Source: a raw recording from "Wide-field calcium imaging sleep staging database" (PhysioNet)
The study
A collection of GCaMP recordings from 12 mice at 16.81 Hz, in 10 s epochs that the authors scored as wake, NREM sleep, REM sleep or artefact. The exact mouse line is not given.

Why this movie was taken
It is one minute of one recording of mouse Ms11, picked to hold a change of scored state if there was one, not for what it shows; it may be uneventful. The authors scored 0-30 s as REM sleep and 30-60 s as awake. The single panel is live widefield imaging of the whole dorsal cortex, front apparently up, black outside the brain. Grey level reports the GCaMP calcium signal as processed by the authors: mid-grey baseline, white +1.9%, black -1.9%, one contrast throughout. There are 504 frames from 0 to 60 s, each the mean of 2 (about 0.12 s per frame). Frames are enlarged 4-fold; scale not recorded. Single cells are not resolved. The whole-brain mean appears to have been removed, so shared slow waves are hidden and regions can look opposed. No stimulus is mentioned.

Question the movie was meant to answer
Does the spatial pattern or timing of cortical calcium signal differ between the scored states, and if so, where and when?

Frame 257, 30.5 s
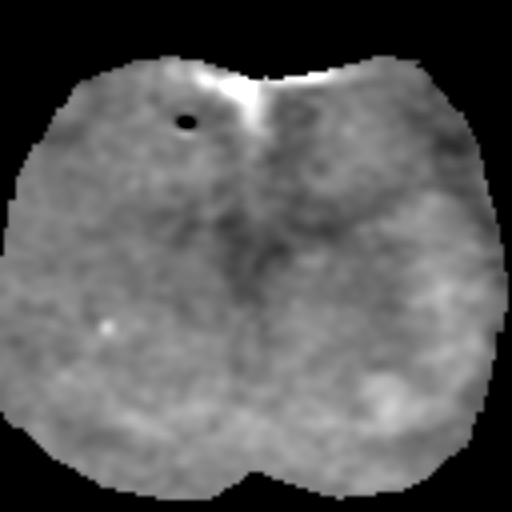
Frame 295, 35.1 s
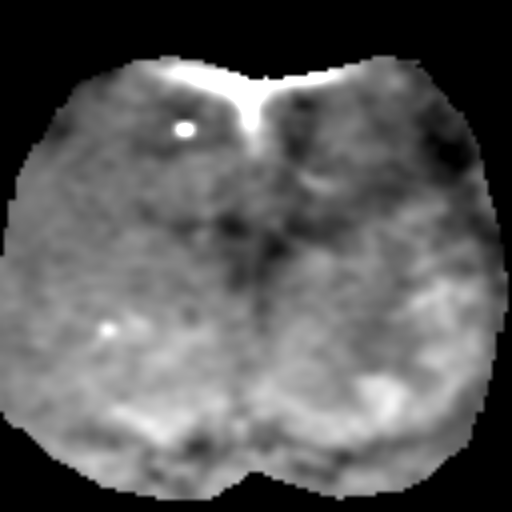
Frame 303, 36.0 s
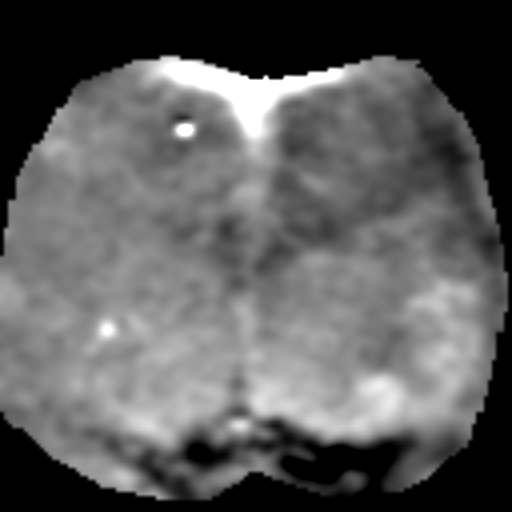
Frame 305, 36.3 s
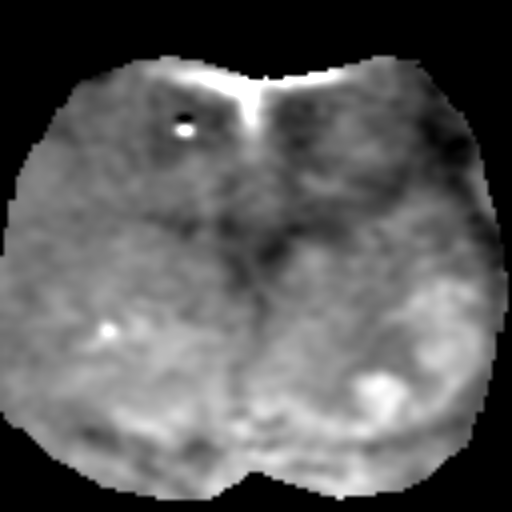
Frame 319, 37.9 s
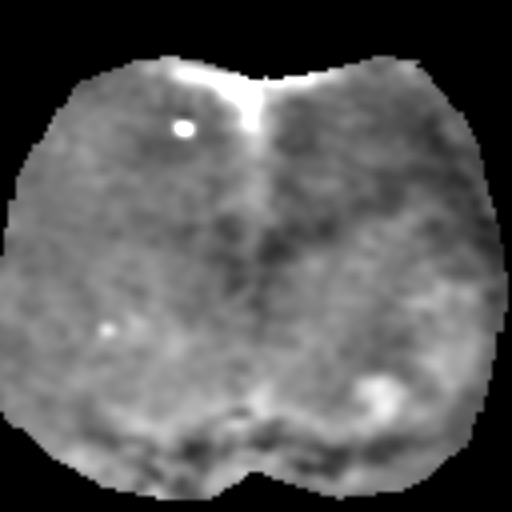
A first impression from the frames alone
A compact one-sided visual patch ramps up before scored waking, plateaus and fades in later wake. Seen: the patch emerges from about 24 s, is clear by 29-30.5 s, reaches about 1.5% near 37 s, has lost half its rise by 41.2 s and reaches baseline near 49 s. Its outline and position stay fixed while the venous margin beside it swings within 0.15 s at 36.0-36.3 s, and no equally compact partner appears opposite. Inference: one higher visual area could carry sustained drive through the REM-to-wake change. A local blood-volume change is an equal rival, because arterioles are known to dilate in REM and constrict after waking.

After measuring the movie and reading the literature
A fixed cortical spot swings slowly around waking
A small spot at the back of one hemisphere brightened slowly in the one waking from REM sleep that could be examined, but a weaker spot on the other side moved with it and the same spot went dark in another recording of the same mouse, so it is not a one-sided signal reserved for waking, and whether blood or nerve activity drives it is untested.

What cannot be tested comes first. Only one REM-to-wake transition of this mouse was available, no blood or reflectance signal exists here, and the correction applied to the data is not stated. So neither recurrence at waking nor the cause is established.

What is seen is solid. In that one transition, a fixed area about one hundredth of the imaged brain, near the back of the right-hand hemisphere in the image, brightens to about 1.5%. Against its surroundings it leaves baseline at about 27 s, is half-risen at 33 s, peaks near 38.7 s and is back at 47 s. It holds still while the posterior margin swings.

The description needs three corrections. The spot is faintly present at 8-16 s with the same local shape (r=0.84). Most of the rise follows the scored boundary, and 10 s scoring cannot place a 27 s onset before waking. It is not one-sided: a partner half as strong, near the mirrored site, follows it at r=0.96 here and 0.93 in fc11, but only 0.32 and 0.48 in fc8 and fc7.

The most informative comparison is fc11. There the same site darkens four times, three in scored wake, with an inverted copy of the outline in the three dips tested (r about -0.9). In fc7 and fc8 no swing of that size occurs. Raised fluctuation at 0.1-0.3 Hz at this site is found in all four Ms11 recordings. So this is a lasting property of one mouse, not an event reserved for waking. Two movies of other mice showed nothing alike, but they hold other transitions.

The cause stays open. In fc11 the site lags its surroundings by 0.95 s, later than 236 of 238 size-matched places, as blood leaking into fluorescence would. But that lag is clear in one of four recordings and absent from the main one. The excess is also not purely slow: at 1-4 Hz it is raised in two of four recordings, without following the event. I put blood as an important contributor at about 50% and slow calcium signal at about 30%.

Processing could matter. Removing the brain mean can set the sign, and scaled regression could leave a high-gain site behind; uniform subtraction or two-frame averaging could not create this local contrast. Choosing one minute for a state change also favours a coincidence with waking.

The nearest opened paper, PMC9653484, reports bilateral occipital dominance in REM; PMC7758068 reports constriction within seconds of waking, and PMC12119086 uneven haemodynamic occlusion. What is left as new is one asymmetric site in one mouse. The dataset's own paper was not found.

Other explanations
(1) Slow calcium signal in a higher visual area across REM-to-wake: about 30%. FOR: fixed compact site, partner near the mirrored position with r=0.96/0.93 in 2 of 4 recordings, raised 1-4 Hz contrast in 2 of 4, near-zero lag in 3 of 4. AGAINST: 4 inverted dips in fc11; fast part does not follow the event; no area map; n=1 transition. A waking-specific or one-sided version is ruled out as stated.
(2) Dim-pixel gain, bone or window defect: about 8%. FOR: 1-4 Hz contrast raised in 2 of 4. AGAINST: pixel-scale noise is not raised (0.0415 vs ring 0.0477; lower than ring in 4 of 4); a correlated partner exists; clouded or thinned bone could still change blood leakage.
(3) Epileptiform focus: about 3%. Known events are brief and large (PMC5604087); this is a 15 s, 1.5% swing. Mouse line unknown.
(4) Motion/registration: about 3%. No jump, fixed centroid, independent of margin.
(5) Mean subtraction alone: about 3%. A uniform subtraction cannot make a patch-minus-ring contrast, but with regionally scaled regression a high-gain site could be left over with either sign; the exact processing is not stated.

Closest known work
Nearest opened: PMC9653484 (passages): cortex-wide GCaMP6s in sleeping mice, global signal removed; occipital/retrosplenial activity dominates REM; PCs generally symmetric; large vessels masked. Same: posterior-versus-anterolateral pattern with global signal removal. Differs: no compact asymmetric focus or REM-to-wake patch in the passages read; here retrosplenial cortex is dark.
PMC7758068 (passages): arterioles dilate about 50% in REM and constrict within a few seconds of waking. Same: large vascular change at this transition. Differs: somatosensory ROIs, no GCaMP focus.
PMC13408869 (passages): REM blood-volume rise starts posteriorly and returns promptly on waking. Differs: ATP/YFP reporters, mostly one hemisphere, no compact focus in passages read.
PMC12119086 (passages): GFP shows spatially uneven haemodynamic occlusion comparable to sensor signals. Differs: awake, no sleep.
PMC5604087 (passages): epileptiform events, large and brief.
Left as new: only the compact, roughly two-to-one asymmetric site with slow swings of either sign in one mouse.

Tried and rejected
Motion/registration: rejected. Venous-margin contamination: rejected. Strict one-sidedness: rejected; my first partner search ended at its box edge and was repeated. REM-to-wake exclusivity: rejected by 4 inverted dips in fc11. Emergence from nothing at 24 s: rejected. My own 'slow-only excess' claim: rejected, 1-4 Hz contrast is raised in 2 of 4 recordings. My own vascular-lag argument: holds in 1 of 4. Fast activity rising with the event: not found in fc10. Simple dim-pixel gain: not supported by pixel noise. Rest-of-brain projection in fc10: partly circular, so not used as proof.

